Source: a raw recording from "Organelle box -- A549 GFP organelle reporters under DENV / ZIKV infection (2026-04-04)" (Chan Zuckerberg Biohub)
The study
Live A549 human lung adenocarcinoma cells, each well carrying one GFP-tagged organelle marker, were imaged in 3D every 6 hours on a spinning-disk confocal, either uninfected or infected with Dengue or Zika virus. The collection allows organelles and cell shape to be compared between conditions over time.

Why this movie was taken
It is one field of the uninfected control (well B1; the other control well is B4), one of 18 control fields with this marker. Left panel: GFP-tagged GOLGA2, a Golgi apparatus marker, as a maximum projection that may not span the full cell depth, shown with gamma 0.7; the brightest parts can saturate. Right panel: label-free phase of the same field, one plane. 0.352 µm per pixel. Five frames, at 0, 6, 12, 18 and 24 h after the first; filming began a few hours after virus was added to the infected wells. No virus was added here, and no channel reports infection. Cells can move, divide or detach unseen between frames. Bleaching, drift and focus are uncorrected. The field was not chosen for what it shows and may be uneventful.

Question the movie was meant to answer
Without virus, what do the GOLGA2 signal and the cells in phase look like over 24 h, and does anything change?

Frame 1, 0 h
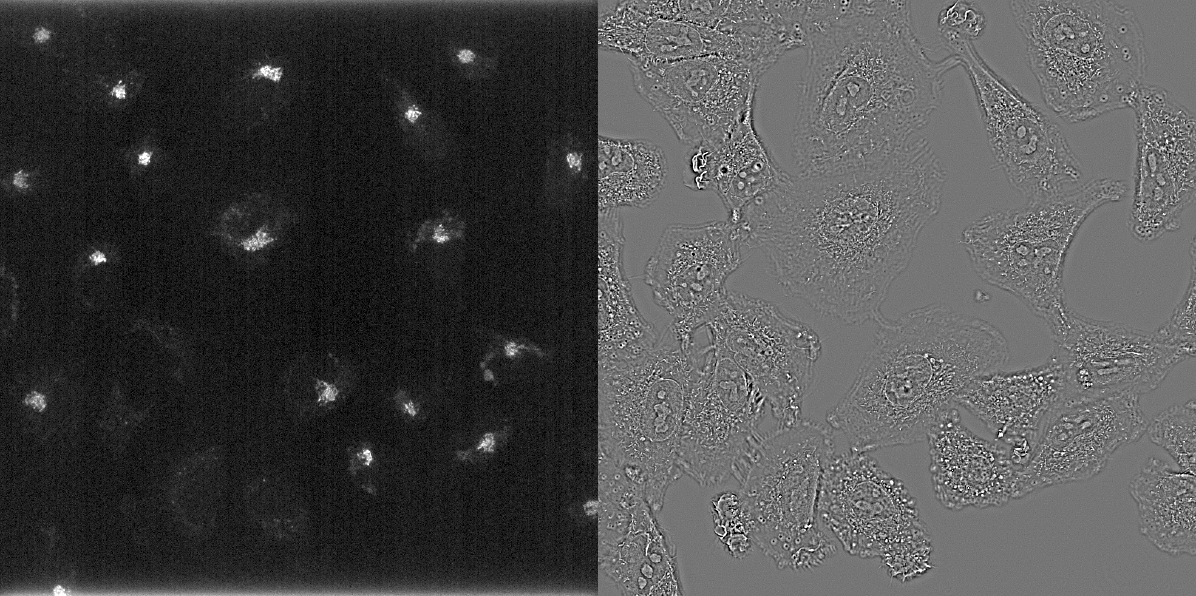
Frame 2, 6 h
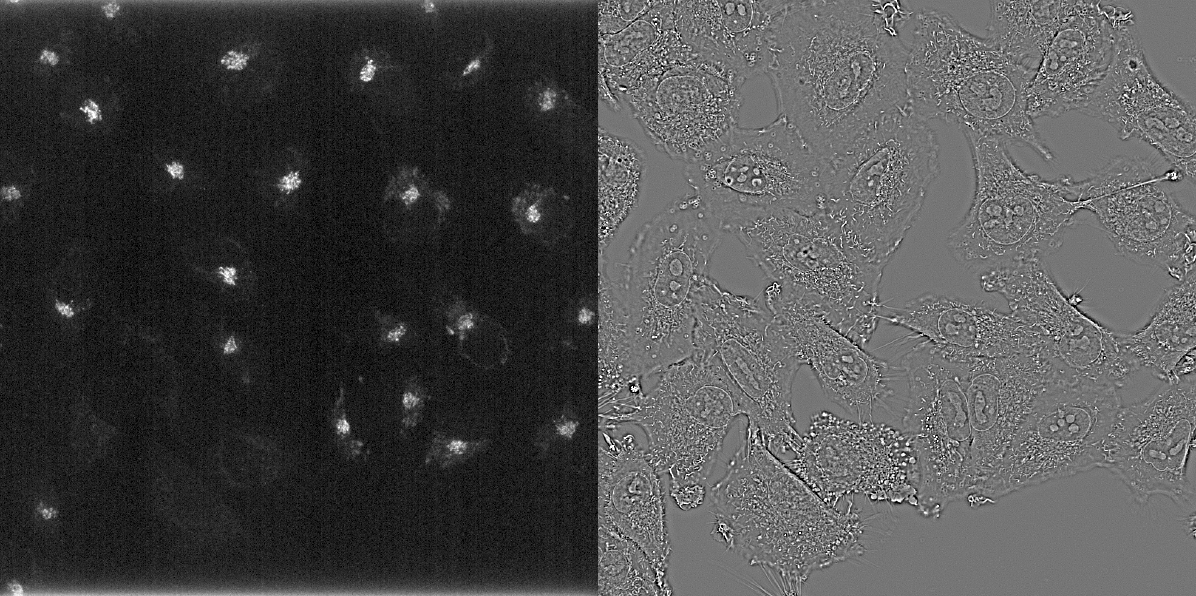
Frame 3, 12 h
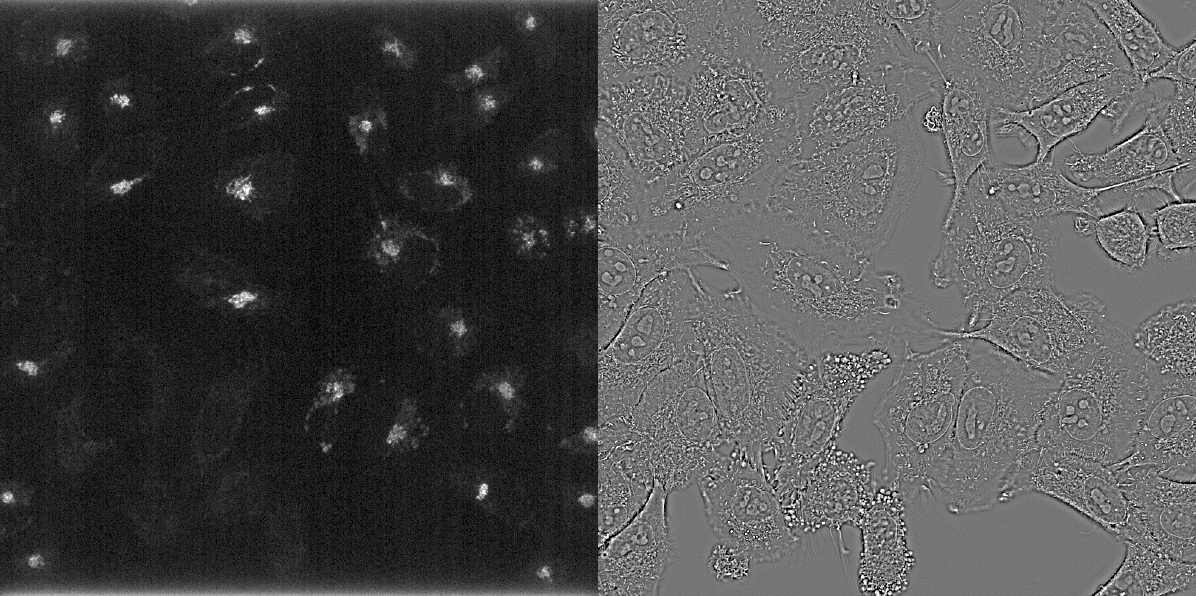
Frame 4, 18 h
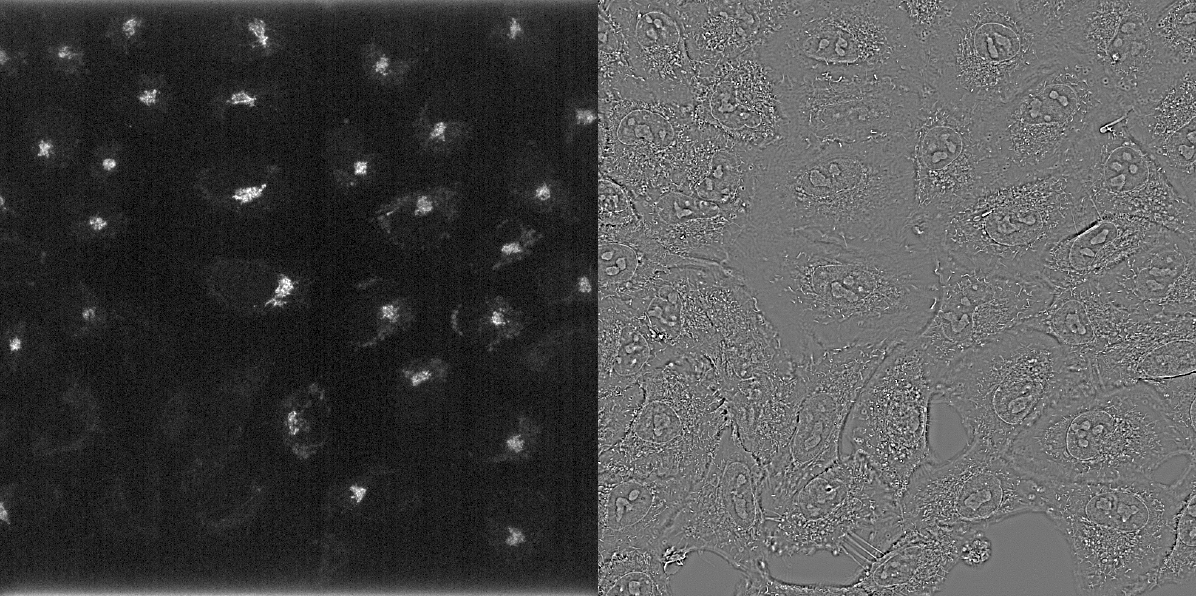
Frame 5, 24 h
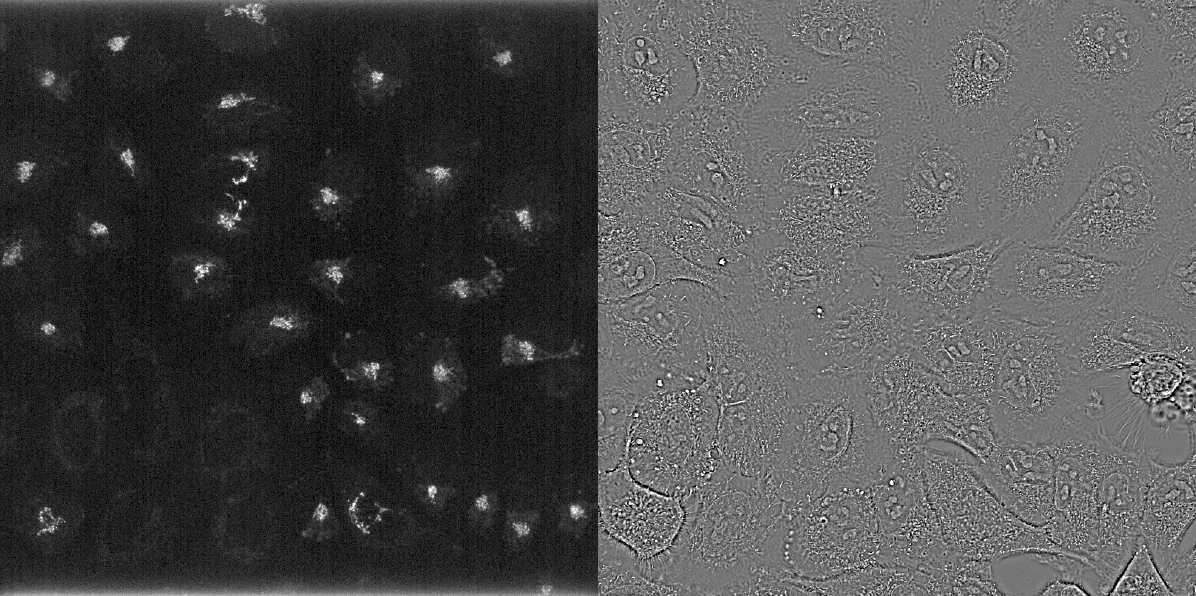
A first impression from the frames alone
The mirror-image pair at 24 h probably has an identifiable single-cell mother, and the earlier pair lies directly beside it. Seen: at 18 h one bright elongated GOLGA2 cluster lies almost midway between the two main clusters of the 24 h mirror-image pair. At 24 h, two elongated clusters also remain just above, about where the 12 h pair lay at 12 and 18 h. Inference: the two pairs come from two neighbouring mothers, and the lower mother divided between 18 and 24 h. This would give a before-and-after view of Golgi splitting and place the paired-arm state within 6 h of mitosis. It is stronger than resemblance alone, but identity across 6 h gaps rests on position.

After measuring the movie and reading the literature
A dividing cell's Golgi, caught before and after
In one place, a single cell with a large Golgi at 18 hours is replaced at 24 hours by two adjoining cells that look like new sisters, each with a large piece of Golgi and a smaller piece facing its sister, which matches the textbook way the Golgi rebuilds at the end of cell division.

What could not be tested comes first. With 6 h gaps and no DNA or tubulin marker, cell identity is by position. The one independent check, summed Golgi signal, does not support it well: the daughters total 1.40 times the mother (1.34-1.52 over methods).

The observation itself is there. At 18 h a flat cell has one nucleus and one bright elongated Golgi. At 24 h two granular cells sit in its place, main Golgi clusters 22.6 µm apart, their midpoint 4.3 µm from the mother's Golgi. Each has a smaller piece facing its sister, well above blank boxes. In phase a dense spot lies exactly between the pieces, and was not there at 18 h. About 2% of random windows hold a spot as dense, but of 38 midpoints between neighbouring Golgi clusters at 24 h only the pair's own does. I infer an intercellular bridge.

The pair just above at 12 h has the same layout and a similar spot, so 2 of 2 mirror pairs in this field do. One cell stood there at 0 and 6 h, and its two probable daughters have a single main Golgi later.

I asked which of 16 local 18 h cells best parents the 24 h pair when other cells may persist, divide or vanish. The proposed mother had the lowest cost at 3 of 3 settings. Two facts count against certainty. The large cell below also seems to be replaced by two smaller ones whose sum fits better (1.07), and one upper-left Golgi at 18 h has no clear successor. I keep 88% for this mother and 95% for the pair being sisters.

A maximum projection and a 6 h excerpt cannot readily create two cell bodies that phase shows independently, though they could bias Golgi totals, and pieces at different heights are flattened together.

In other controls, division pairs occur in 3 of 3 movies, with facing Golgi pieces clear in 2; none gave a before-and-after lineage. One Dengue field showed no clear bridge-linked pair, which says nothing about infection.

The record has no paper. The biology is in print: a review describes two Golgi ribbons per telophase daughter, the smaller close to the midbody, later joining the larger (PMC4679863). This is one more example. It suggests, untested here, that such pairs should be excluded when Golgi fragmentation is scored in infected wells.

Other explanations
(1) Another mother, chiefly the large cell below at (282,290), Golgi 215. For: that cell too appears to give way to two smaller Golgi at 24 h (202,270 and 284,322; 113+116=229, ratio 1.07), a better sum than the proposed mother's, so intensity favours nothing. Against: it ranks second or lower at every setting, 161 to 220 px worse. About 8%; the unaccounted upper-left cells or an unseen one add about 4%. (2) Two unrelated neighbours with facing arms. Against: no other neighbouring-cluster midpoint at 24 h, 0 of 37, holds such a dense spot; but 2% of random windows do. About 4%. (3) One binucleate cell with a broken Golgi. Against: two granular bodies meeting at one spot. About 1%. (4) Drift or image artefact. Against: near neighbours shift only 6-43 px in differing directions and phase shows two bodies independently. Under 1%.

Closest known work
Nearest: PMC4679863 (opened; Valente and Colanzi 2015, review): in telophase each daughter forms two Golgi ribbons on opposite sides of the nucleus, the larger next to the centrosome, the smaller close to the midbody, which then migrates and fuses with the larger; it cites Altan-Bonnet 2006 and Goss and Toomre 2008 (not opened). Same: two unequal pieces, smaller one facing the sister, later one compact Golgi. Differs: A549, GFP-GOLGA2, 6 h sampling, no centrosome marker. Left as new: nothing beyond another example. Other papers opened: PMC9263219, PMC8834581 (18, 30), PMC10941482 (24), PMC6664238 (34), PMC5879097 (23): Golgi disassembly and re-formation in division, bridge-side piece not in passages read. PMC6071775, PMC6754406, PMC8781846 (31, 32, 35): nothing on this layout in passages read. From memory only: a paper on 'Golgi twins in late mitosis'; searched for, not found.

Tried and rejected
Global registration (a check errored): uninformative. Golgi sum as proof of identity: came out against it (1.40-fold; the rival below matches its own pair at 1.07). Percentile of the bridge spot in a check: biased, replaced by an equal-window null. One-to-one assignment: absurd long links, up to 352 px, because cells divide; replaced by an assignment that allows division and loss. The earlier claim that all flanking cells are accounted for: withdrawn.

